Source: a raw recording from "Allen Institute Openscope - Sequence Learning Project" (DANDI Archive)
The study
Head-fixed mice on a running wheel passively watch three 2 s natural movie clips (A, B, C) while a two-photon microscope images four visual cortical areas at two depths each. Random-order sessions come before and after training on the fixed sequence A-B-C.

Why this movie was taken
One of many recordings, not chosen for its content and possibly uneventful; a random-order session with no earlier training on record. Awake female mouse 687158 (126 days, Cux2-CreERT2;Camk2a-tTA;Ai93), lateromedial visual cortex (LM), 274 µm deep, 50 min into the session. GCaMP6f in upper-layer excitatory neurons brightens when a cell fires. Left: fluorescence; right: same field as dF/F against each pixel's clip median (black 0%, white +78%); flickering speckle is noise. 142 frames, about 0.42 s apart (4 raw frames averaged), 0 to 59.32 s; 1.21 µm per pixel; smoothed, motion-corrected by the authors. Onsets (s): C -1.3, A 0.7, A 2.8, B 4.8, C 6.8, B 8.8, grey 10.8, 12.8, B 14.8, C 16.8, B 18.8, grey 20.8, 22.8, 24.8, 26.8, C 28.8, grey 30.8, B 32.8, grey 34.8, B 36.8, grey 38.8, B 40.8, C 42.8, B 44.8, A 46.8, grey 48.8, C 50.8, grey 52.8, 54.8, A 56.8, C 58.8. The mouse runs throughout (3 s means 20-65 cm/s, highest at 42-48 s).

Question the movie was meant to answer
Which cells change in brightness, when, and does this relate to the clips, grey screen or running?

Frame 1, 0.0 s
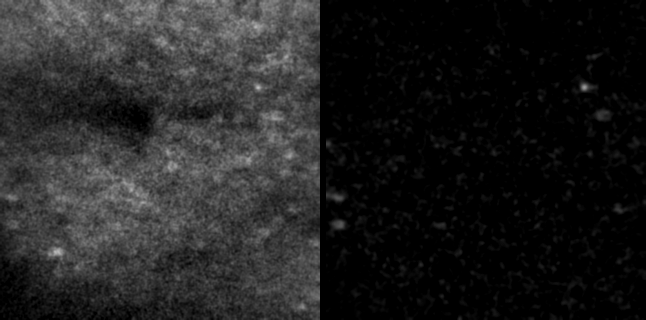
This field holds excitatory neurons of the upper layers of LM, a higher visual area that receives strong input from primary visual cortex. When such a neuron fires, calcium enters through voltage-gated channels, binds GCaMP6f and raises its fluorescence; the signal then takes some hundreds of milliseconds to decay, so each brightening reports a recent burst of spikes rather than single ones. The diffuse glow between cells is probably neuropil, the mesh of labelled dendrites and axons, and the dark branching band is probably a blood vessel, or the shadow of one above, which holds no indicator.

The recording asks whether cells prefer particular clips, respond to grey, or follow running, which in mouse visual cortex is known to change response gain. With no earlier training on record, it samples responses before the sequence is learned.

Now, about 1.3 s into clip C, the population is mostly quiet, with activity confined to a few cells. In dF/F, a compact source beside the right end of the vessel is brightest, a rounder, soma-like one lies just below it, and two weaker ones sit at the opposite edge. They may be responding to C, but one moment cannot separate that from spontaneous or running-related firing.

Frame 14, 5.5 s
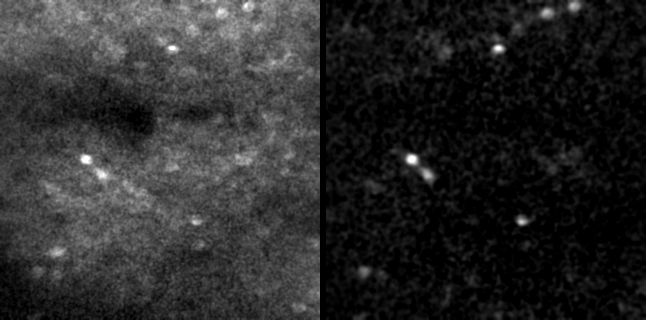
The active set of neurons keeps turning over, and a stronger group fires about 0.7 s into clip B. The earlier sources beside the vessel have faded by 0.8 s, when a cell just above it and one at the field corner are bright. The corner cell was already brightening at 0.4 s, before A, so late C probably started it. The other appears only at 0.8 s, and each frame averages about 0.4 s, so C's last moments or A's first could have driven it. Both dim over the next second, consistent with GCaMP6f decay after a brief burst. The diffuse signal also jumps at 0.8 s and falls back through A, as expected of neuropil driven by a new clip.

The two A presentations recruit mostly different cells. Two faint sources below the vessel recur about 1 s into each, hinting at A-locked firing, but the brightest cell in the second A was nearly silent at that phase in the first.

That same cell dims before B, then brightens again alongside a closely spaced pair below the vessel that was quiet at 4.6 s; the lower of the pair starts first, at 5.0 s. They may be neighbours sharing input, or one cell and its process. Steady running alone does not readily explain such selective switching, but B preference needs its next repeats.

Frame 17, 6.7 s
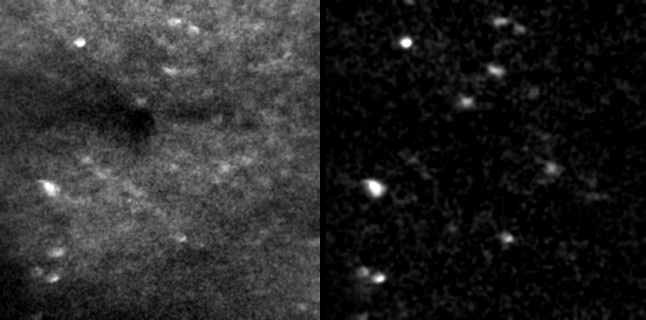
Successive small groups of LM neurons fire as clip B unfolds, so activity passes from cell to cell within one 2 s clip. The pair below the vessel and the bright cell above it lose half to two-thirds of their signal by 5.9 s, as expected of GCaMP6f after a short burst. By then a cell near the upper field edge has fired, along with an elongated source beside the pair. That source weakens slightly, then becomes one of the brightest at 6.7 s, suggesting renewed spiking. A compact cell above the vessel joins at 6.3 s and strengthens.

All of this precedes C's onset at 6.8 s, so it cannot be a response to C. Different cells may be driven by different moments of the clip, although spontaneous firing remains possible until B repeats. Sustained running probably raises overall gain rather than setting this order.

At 5.9 s, the elongated source trails a thin streak, probably an obliquely cut dendrite. The pair itself is better read as two neurons: the lower one began firing about 0.4 s earlier and lost its signal faster.

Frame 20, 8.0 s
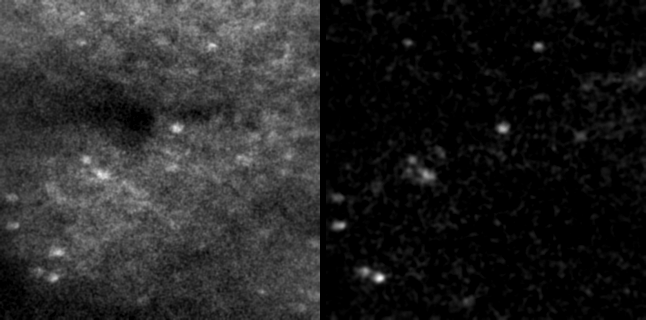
The switch to clip C at 6.8 s is followed by a change in which neurons fire. The strongest late-B cells, including the elongated one and the compact one above the vessel, fade progressively through 8.0 s, consistent with GCaMP6f clearing calcium after spiking stops.

At 7.2 s, 0.4 s into C, the lower member of the pair below the vessel lights up together with a thin curved process, probably a dendrite invaded by the same spikes. Its partner stays almost dark and rises only weakly by 8.0 s, so these are two neurons, not one cell and its branch. The process fades by 7.6 s while the body dims more slowly, as expected if the thin branch clears calcium faster.

A cell at the vessel's right end then brightens from 7.6 to 8.0 s, with two cells at the opposite field edge. The edge cells lie where two weak ones were active about 1.3 s into the first C, the first hint of C-locked firing; the vessel-end cell was silent then. The pair near the lower corner dims, then re-brightens, so it fires in both B and C.

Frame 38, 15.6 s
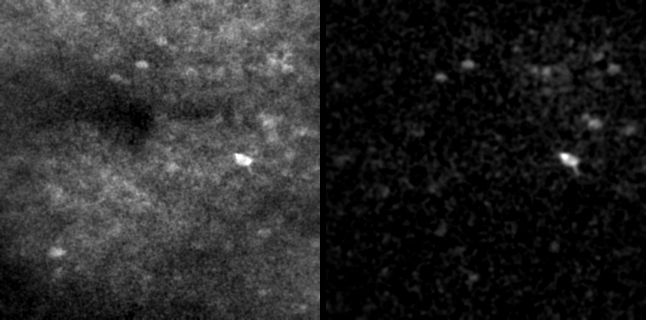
The second B engages LM neurons in turn, then grey leaves only a few firing. A cell below the vessel fires 0.5 s into B, with a thin streak, probably a neurite, lighting up across the vessel. By 10.5 s it has dimmed and another cell to its left, the upper member of the earlier pair, is brightest, leaving a weak residue 1.3 s later as GCaMP6f decays.

During grey, the diffuse dF/F signal falls, suggesting reduced neuropil activity without patterned visual drive. Yet a cell above the vessel rises weakly by 11.8 s and fires strongly from 12.2 s, 1.4 s into grey, staying near its maximum to 13.9 s. A second neuron further right joins at 12.6 s, and the first cell's neighbour fires from 13.5 s and peaks at 13.9 s. That is late for a simple offset response; ongoing cortical or running-related input is possible, but running alone does not explain this staggered order.

By 0.8 s into the third B, these cells have faded to about a third or less, neuropil signal returns and a cell with a short process fires. The lower-corner pair is silent, weakening the case for reliable B-locking.

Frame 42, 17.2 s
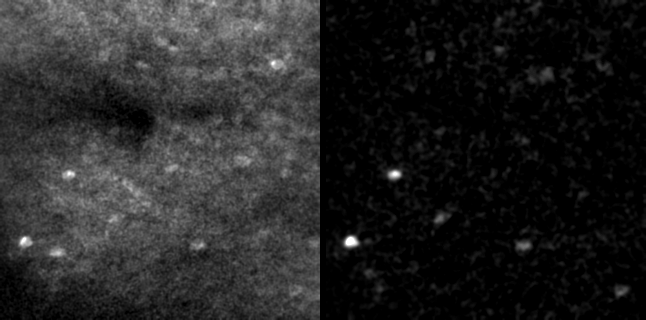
LM neurons again fire in turn through the second half of clip B, and a different group takes over as C begins. The cell with the short process fades steadily from 15.6 to 16.8 s, and its process is lost first, by 16.0 s. A source just below lies roughly along that process, but it peaks at 16.4 s as the first cell wanes, so it is probably a separate neuron, not the same cell's dendrite. A cell above the vessel's right side fires briefly at 16.0 s. One of the cells above the vessel, still weakly active at 15.6 s, re-brightens at 16.4 s, suggesting a fresh burst.

Near the lower left edge, a neuron appears at 16.8 s, right at C's onset, and strengthens by 17.2 s; each frame averages about 0.4 s, so the end of B or C's first moments could have started it. The neuron above it is the cleaner C candidate: weak at 16.0 s and almost silent afterwards, it is bright 0.4 s into C. A bright nearby cell stays flat in dF/F, so it has high resting fluorescence, not new firing.

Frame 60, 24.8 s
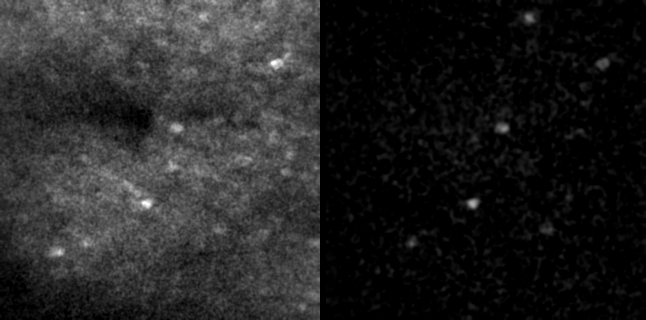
As the visual drive gives way to grey, LM's activity narrows to a few neurons that keep firing without a movie. The two cells that were bright early in C are nearly silent 1.3 s later, consistent with brief bursts, while a far-right neuron above the vessel fires strongly from 0.9 s into C. It falls to about half by 18.9 s, then surges again 1.0 s into B, so it fired separate bursts in the two clips. The field-edge cells active mid-C earlier are silent now, weakening that hint of C-locking.

A cell below the vessel is brightest at 21.0 s, 0.2 s into grey, so late B or the switch itself could have driven it. Three more neurons brighten by 21.5 s: one at the vessel's right end, one near the lower left edge and one below the vessel, so the end of a clip is followed by wider recruitment. The vessel-end cell stays near maximum to 22.7 s, then fades.

The diffuse signal falls again, supporting less neuropil activity during grey. The cell below the vessel dims by 21.9 s but re-brightens at 22.7 and 24.0 s; GCaMP6f decay cannot do that, so it keeps bursting without a movie.

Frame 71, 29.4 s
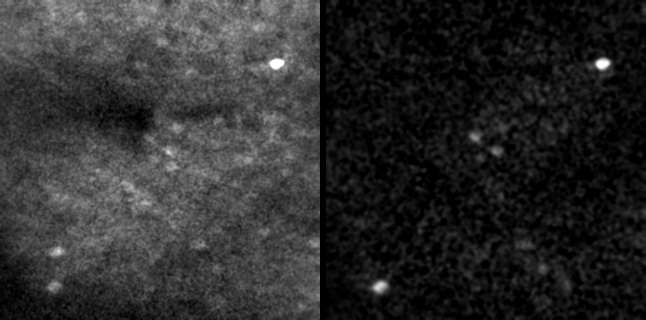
The return of clip C replaces LM's sparse grey-period firing with a new active group and lifts the diffuse dF/F signal, supporting renewed visual drive to the neuropil. During grey, the cell below the vessel fades gradually and is nearly silent by 28.6 s, so its prolonged spiking has stopped. The neuron at the vessel's right end dims, then bursts at 26.9 s and decays over the next 1.7 s. One grey period simply follows another at 26.8 s, so ongoing cortical input is a likelier cause than a visual change.

By 0.6 s into C, the far-right neuron above the vessel is brightest. It was weakly active through much of grey but silent at 28.6 s, so C probably drove it without being its only trigger; it also fired 0.9 s into the previous C, a modest case for C drive. A neuron near the lower left corner also fires, but it is well over 50 µm from the one active there early in the previous C, so that response does not repeat. Two weaker sources below the vessel's thick end are at new positions too.

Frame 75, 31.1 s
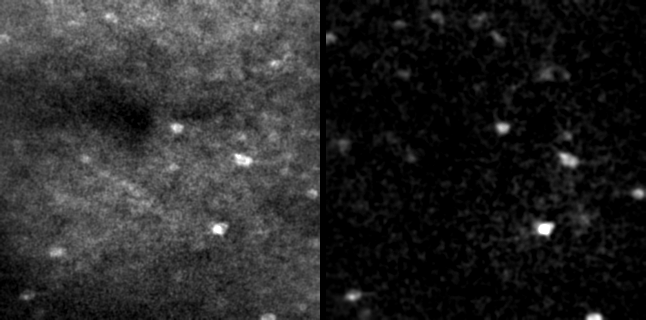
Several LM neurons fire almost together as clip C gives way to grey at 30.8 s, a sharper and more synchronous change than the cell-by-cell turnover during the clip. As C runs, the cell far to the right stays bright to 29.9 s, then fades over about 0.8 s, and the one near the lower left corner is gone by 30.3 s, in line with GCaMP6f decay. Another right-side cell fires only briefly at 30.3 s. A cell near the upper field edge peaks at 30.7 s, 1.9 s into C; it was silent late in the previous C, so a late-C preference is not supported.

At 31.1 s, a cell well below the vessel, one beside the vessel's right end and others toward the field edges brighten from near silence or a weak level. The elongated source to the right was already weakly active at 30.7 s, so late C probably began driving it. The rest could be answering the clip's disappearance, or C's last moments. The vessel-end cell also fired soon after the last clip-to-grey switch, when B ended, so release from a clip is a fair candidate for it.

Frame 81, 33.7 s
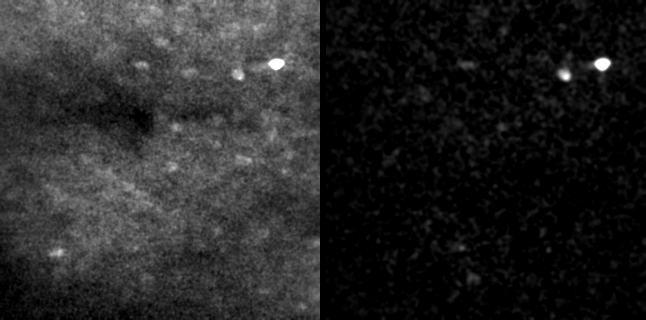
The synchronous group splits once grey is under way. The elongated neuron and most of those near the field edges lose most of their signal by 31.6 s, as after one brief burst around the end of C. The cell at the vessel's right end instead strengthens through 31.6-32.0 s, so it kept spiking without a movie. The one well below fades over about 2 s, probably with some added spikes.

The far-right neuron above the vessel fires abruptly 0.8 s into grey, then dims until B begins at 32.8 s. It re-brightens strongly 0.4 s into B, with a short process faintly visible by 33.7 s, and a neighbour joins it 0.9 s into B. That neighbour fired briefly at about the same phase of the third B, at 16.0 s, which makes it a candidate for B-locked firing. Diffuse dF/F signal recovers too, consistent with renewed visual drive to the neuropil. B probably triggered the far-right cell's second burst, but the same cell fired in C and in grey, so it is not selective for B. Continuous running does not explain this timing.

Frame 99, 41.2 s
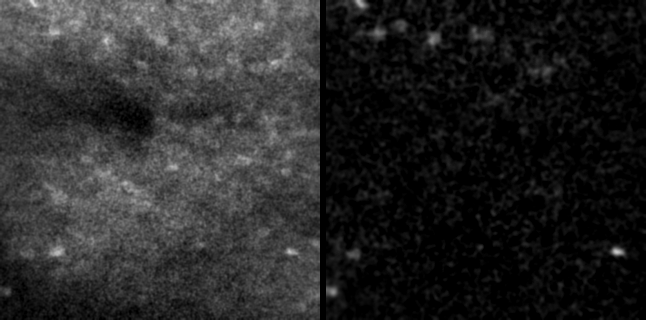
The far-right neuron fires in two presentations of clip B but not by the same phase of the third, so its drive looks strong yet unreliable. It stays bright to the end of the first B, dims by 1.4 s into grey, and re-brightens 0.6 s into the next B, showing fresh spiking. It then fades almost to silence during grey and is still near baseline 0.4 s into the third B, a phase at which it fired strongly before. Adaptation or changing cortical state could explain this; cells nearby keep their sharpness, so a focus shift is unlikely.

Its neighbour repeats at 1.1 s into the second B, but at less than a third of its earlier amplitude, so its timing holds while its strength varies. The diffuse signal falls in both grey periods and recovers with each B, strengthening the case for visually driven neuropil.

Soon after the first B gives way to grey, a neuron near the upper edge brightens, and the two that led the previous clip-to-grey switch, at the vessel's right end and well below it, return weakly. During the second grey, another cell near the upper edge fires. It remains weakly active as other cells there, and one near the lower right corner, join early in B.

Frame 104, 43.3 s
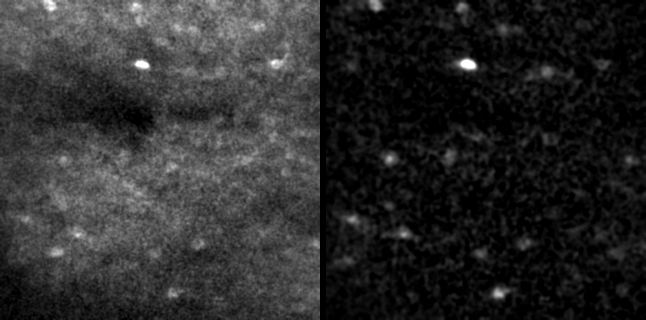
Clip B again drives LM neurons one after another, and a stronger group takes over as C starts. The upper-edge cells fall silent, while a cell below the vessel and another to the right above it fire 0.9 s into B. The latter peaks 0.4 s later. It is the far-right neuron's neighbour, which also fired about 1 s into the Bs at 14.8 and 32.8 s and weakly at 36.8 s, so it is the best candidate so far for B-locked firing, though it missed earlier Bs.

A neuron above the vessel fires weakly at 42.1 s, dims, then bursts strongly at 42.9 s and stays bright at 43.3 s. Its first spikes precede C, so C could have driven only the later burst.

Near the lower edge, a neuron brightens from near silence at 42.9 s. It lies more than 100 µm from the lower-left cells active early in the previous two Cs, so early C is recruiting different neurons each time. Several weaker cells join by 43.3 s. Running is near its fastest now, so higher gain may contribute alongside C.

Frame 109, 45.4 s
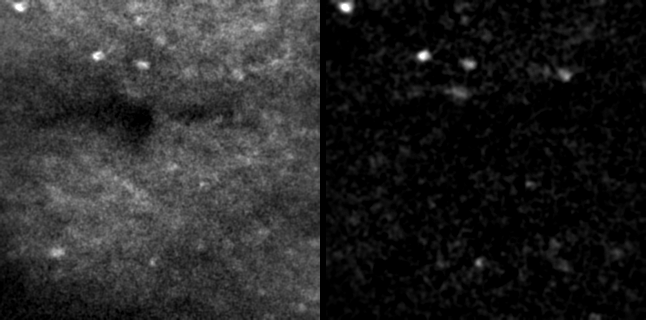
LM neurons fire brief bursts through clip C, and a new group recruits around the switch to B at 44.8 s. The lower-edge cell is nearly gone by 43.8 s, so its firing was confined to early C. The strong neuron above the vessel dims through 44.2 s, then brightens again by 44.6 s. GCaMP6f decay cannot do that, so it fired a fresh burst, probably before B began. A small cell below the vessel also rises at 44.6 s, peaks at 45.0 s and has almost faded by 45.4 s.

A corner cell, already at half strength at 44.6 s, and the strong neuron's left neighbour are bright 0.2 s into B. Late C probably started the corner cell's response. The corner cell and the strong neuron sit exactly where two cells were bright just after the first C, which supports late-C drive. The end of C therefore recruits several cells even when another clip follows, not only when grey does.

By 0.6 s into B, a right-hand cell and a diffuse source at the vessel's edge join. The right-hand cell is the same neighbour that fired in mid-B before, which strengthens its link to B. Fast running may raise gain, but firing stays selective.

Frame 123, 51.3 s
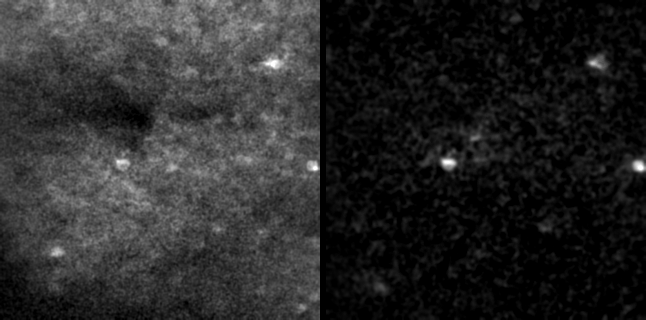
LM neurons pass activity through the third A, fall nearly silent late in grey, then a new group answers C. The left neighbour of the strong neuron above the vessel is almost dark by 1.5 s into B, while the strong neuron itself re-brightens and declines only slowly through A, so it kept spiking.

By 0.7 s into A, the far-right neuron fires intensely along with two cells below the vessel. It stays near maximum for about a second and then decays, too slowly for one brief burst. Having also fired in B, it is not selective for one clip, and fast running may have raised its gain. Late in A, a lower-right corner cell and one just below the vessel fire; the latter is gone 0.8 s later.

From 0.4 s into grey, a cell near the upper edge and one well below the vessel brighten, before diffuse dF/F falls further. Both also brightened soon after the B-to-grey switch at 34.8 s, and the lower one led the C-to-grey switch at 30.8 s, so they may be driven by a clip's disappearance. By 0.5 s into C diffuse signal recovers, and a cell below the vessel and one at the field edge fire. A source about 10 µm beside the far-right neuron also fires, probably a separate cell.

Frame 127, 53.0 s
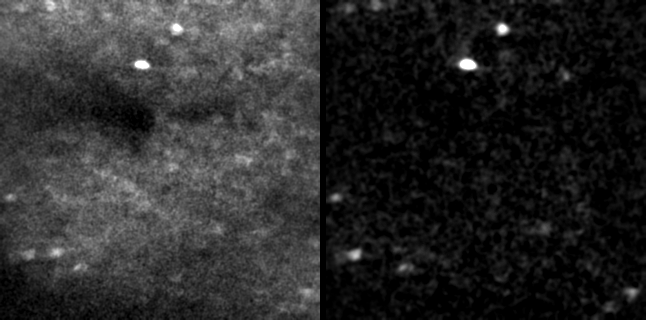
LM neurons fire in turn through clip C, then a wider group lights up around its end, 0.2 s into grey. The cell below the vessel dims by 51.7 s, rebounds at 52.2 s and is silent by 53.0 s, so it fired at least two bursts. The cell at the right field edge and the source beside the far-right neuron fade as GCaMP6f clears calcium. A neuron at the opposite edge peaks at 52.2 s, 1.4 s into C; it was weakly active at that phase of the first two Cs, though not in those between, so it is a modest C candidate.

The strong neuron above the vessel fires from silence at 52.6 s, 1.8 s into C, and brightens further by 53.0 s. It burst again at the same phase of the previous C and was bright as the first C ended, so late C is a better candidate driver than grey. Its neighbour toward the upper edge appears only at 53.0 s, as it did after the B-to-grey and A-to-grey switches at 34.8 and 48.8 s, so it is the stronger candidate for a response to a clip's disappearance. Several weaker cells toward the lower corners appear too. The end of C thus probably mixes late-C cells with offset cells.

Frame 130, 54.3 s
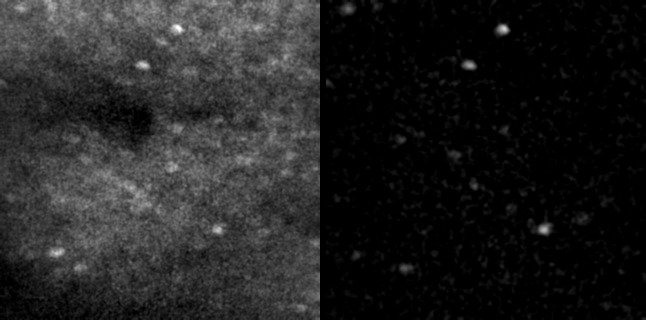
LM neurons settle from the burst around C's end into sparser firing as grey continues, but individual cells stop at different times. The brightest neuron above the vessel holds to 53.4 s and then dims steadily, as expected if its spiking largely ended with C and GCaMP6f is clearing a large calcium load. Its neighbour nearer the upper edge is still near maximum at 53.9 s, so it probably kept spiking into grey.

Near the lower left, one neuron peaks at 53.4 s, 0.6 s into grey, while the cell just above it is already fading in dF/F. A neuron well below the vessel also rises at 53.4 s, dips, and is bright again at 54.3 s, suggesting repeated spiking without a movie. It is the cell that led the C-to-grey switch at 30.8 s and fired again after those at 34.8 and 48.8 s. With the upper neighbour it forms a small set that fires mainly just after a clip gives way to grey, which favours a delayed offset response over chance cortical input, though both cells missed some switches.

Diffuse dF/F drops by 53.4 s, again consistent with reduced visually driven neuropil activity.

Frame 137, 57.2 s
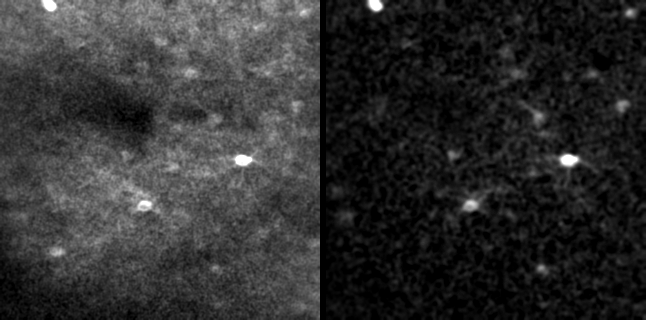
LM neurons fall almost silent in late grey, then a strong, selective group fires abruptly as clip A begins. The two cells above the vessel and the one well below it fade at different rates and are dark or barely visible by 55.5 s, consistent with spiking stopping and GCaMP6f clearing calcium. A small cell below the vessel brightens at 56.8 s, in the frame where A starts and the diffuse signal is already lifting, so A's first moments could have driven it; it holds a weak signal 0.4 s later.

By 57.2 s, 0.4 s into A, a neuron right of centre and one at the upper field edge fire intensely from near silence. Thin processes extend from the first, probably dendrites filled with calcium during a strong burst. A ring-shaped cell below the vessel also fires, its dark centre probably the indicator-poor nucleus; it is probably the one that kept bursting through grey at 21-25 s, so it does not need A. Diffuse dF/F rises to its highest level of the recording, again supporting visually driven neuropil.

This is the first A to follow grey, so recovery from adaptation or a general onset response could explain the burst as well as A's content.

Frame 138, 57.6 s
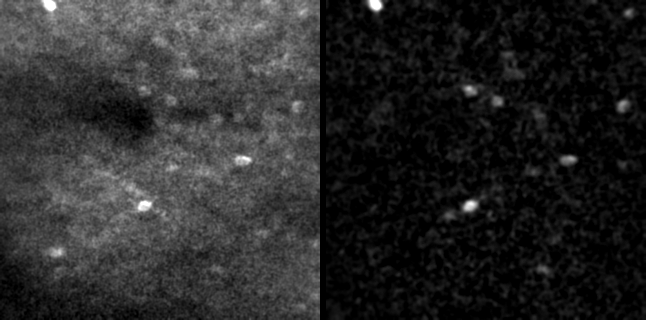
LM's response to clip A shifts from its abrupt onset burst to sequential firing, as some neurons stop within half a second and others start. By 0.8 s into A, the neuron right of centre has lost much of its signal and its processes are no longer visible. Its spiking probably stopped soon after the burst, with GCaMP6f signal falling faster in thin dendrites than in the larger soma. A weaker cell above it fades in the same way, along with its process.

The ring-shaped cell below the vessel instead brightens, so it kept spiking, and two cells above the vessel fire from near silence. Their delay makes a later moment of A a likelier drive than the grey-to-clip switch alone, though one presentation cannot exclude spontaneous firing. The upper-edge cell remains saturated on this display, so any decline is hidden.

Diffuse dF/F slips back although A continues, suggesting that the neuropil's rise was partly a transient onset response. Running alone does not explain these opposite changes.

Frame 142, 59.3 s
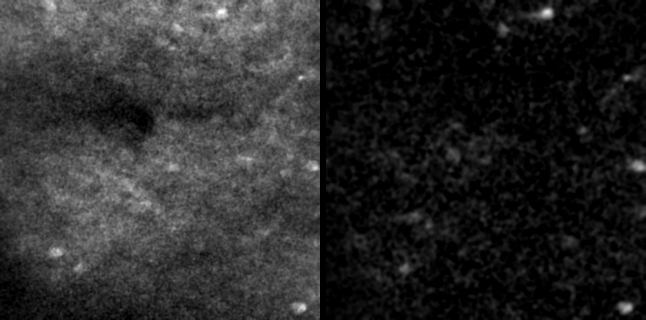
LM neurons end clip A with a late, strong burst in a different cell, then pass activity to another group as C begins. The ring-shaped cell loses most of its signal between 57.6 and 58.1 s, and the upper-edge cell fades more gradually, consistent with spiking stopping and GCaMP6f clearing calcium. A lower-right corner cell then fires intensely from near silence by 58.5 s, 1.7 s into A, and decays through 59.3 s. The same cell fired at this phase of the previous A, which supports late-A locking, although it was nearly silent late in the first two.

Another neuron near the upper edge is active 0.1 s into C and strengthens by 59.3 s. It also brightened as the first two As ended, when A and then B followed, so late A is a likelier driver than C's content. The right field-edge cell appears 0.5 s into C, as it did in the last C, making it a fair C candidate. Diffuse dF/F falls late in A and partly recovers with C, so neuropil activity follows clip onsets and changes, not simply whether a movie is present.

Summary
Excitatory neurons in upper-layer LM fired sparsely, in bursts that GCaMP6f reported as rapid brightening followed by a decay of about a second. The active group kept changing, often within one clip: successive cells fired through the first B (5.5-6.7 s), and different cells were active by early C (17.2 s). During grey, firing usually narrowed to a few cells, but some burst without a movie (12.2, 24.0 and 26.9 s). Wider groups lit up around the end of C, both when grey followed (31.1 and 53.0 s) and when B followed (44.6-45.0 s), and another fired abruptly when A followed grey (57.2 s). Diffuse dF/F, probably neuropil, generally rose within half a second of a clip and fell in grey. Some fine processes brightened with nearby cell bodies and faded sooner, as expected of thin dendrites. The simplest reading is that changing visual features recruit different cells on top of ongoing cortical activity, with running possibly setting gain. Silence here means no detectable burst: under typical population imaging, single spikes are mostly missed (PMC8060029).

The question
The movie answers this partly. Which cells brighten, and when, is clear; the link to clips is suggestive. Activity patterns resembled each other more across repeats of one clip than across different clips (correlation 0.12 against 0.02), so clip content matters, but weakly beside trial-to-trial change. The best candidates are a cell next to the far-right neuron, about 1 s into five of eight Bs (16.0, 33.7, 42.1 and 45.9 s, weakly 37.9 s); a lower-right corner cell late in the last two As (48.4, 58.5 s); and a cell above the vessel late in two Cs (44.6, 52.6 s) and bright as the first C ended. The cells active near the lower edge early in three Cs were three different neurons. The far-right neuron fired in C, B, A and grey, so it is not clip-selective. Clips versus grey shows best in the diffuse signal, as it also does in another mouse that never ran, so running is not required. Running never stopped here and its 3 s means track the signal only weakly, so its effect remains untested; elsewhere its sign varies among visual areas (PMC8967903).

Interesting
1. A few cells fired mainly in grey. One well below the vessel brightened after four of seven clip-to-grey switches (31.1, 35.8, 49.6, 53.4 s), one near the upper edge after three (35.3, 49.6, 53.4 s), and one at the vessel's right end strongly after two (21.9, 32.0 s). They may answer a clip's disappearance, or be released from suppression by it. I am fairly confident that they prefer grey, less so of the cause, since each missed some switches and they were picked from many cells. Freezing the last frame, or ending clips early, would separate these.

2. The far-right neuron was silent in the first three Bs, fired in the next three (19.8, 33.7 and 37.4 s), stayed nearly silent through the seventh, then burst in A (47.5 s). Adaptation or shifting cortical state could explain this; no drift or focus change accompanied it. I am confident that it varied, but not why. Many spaced B repeats, with pupil and running tracked, would test it.

3. A cell near the lower left stays bright in raw fluorescence but varies by only about 3% through the minute. It may overexpress GCaMP6f, carry high resting calcium or fire tonically. The steady brightness is fairly certain, the cause unknown. Targeted electrical recording, and imaging for indicator in its nucleus, would help.

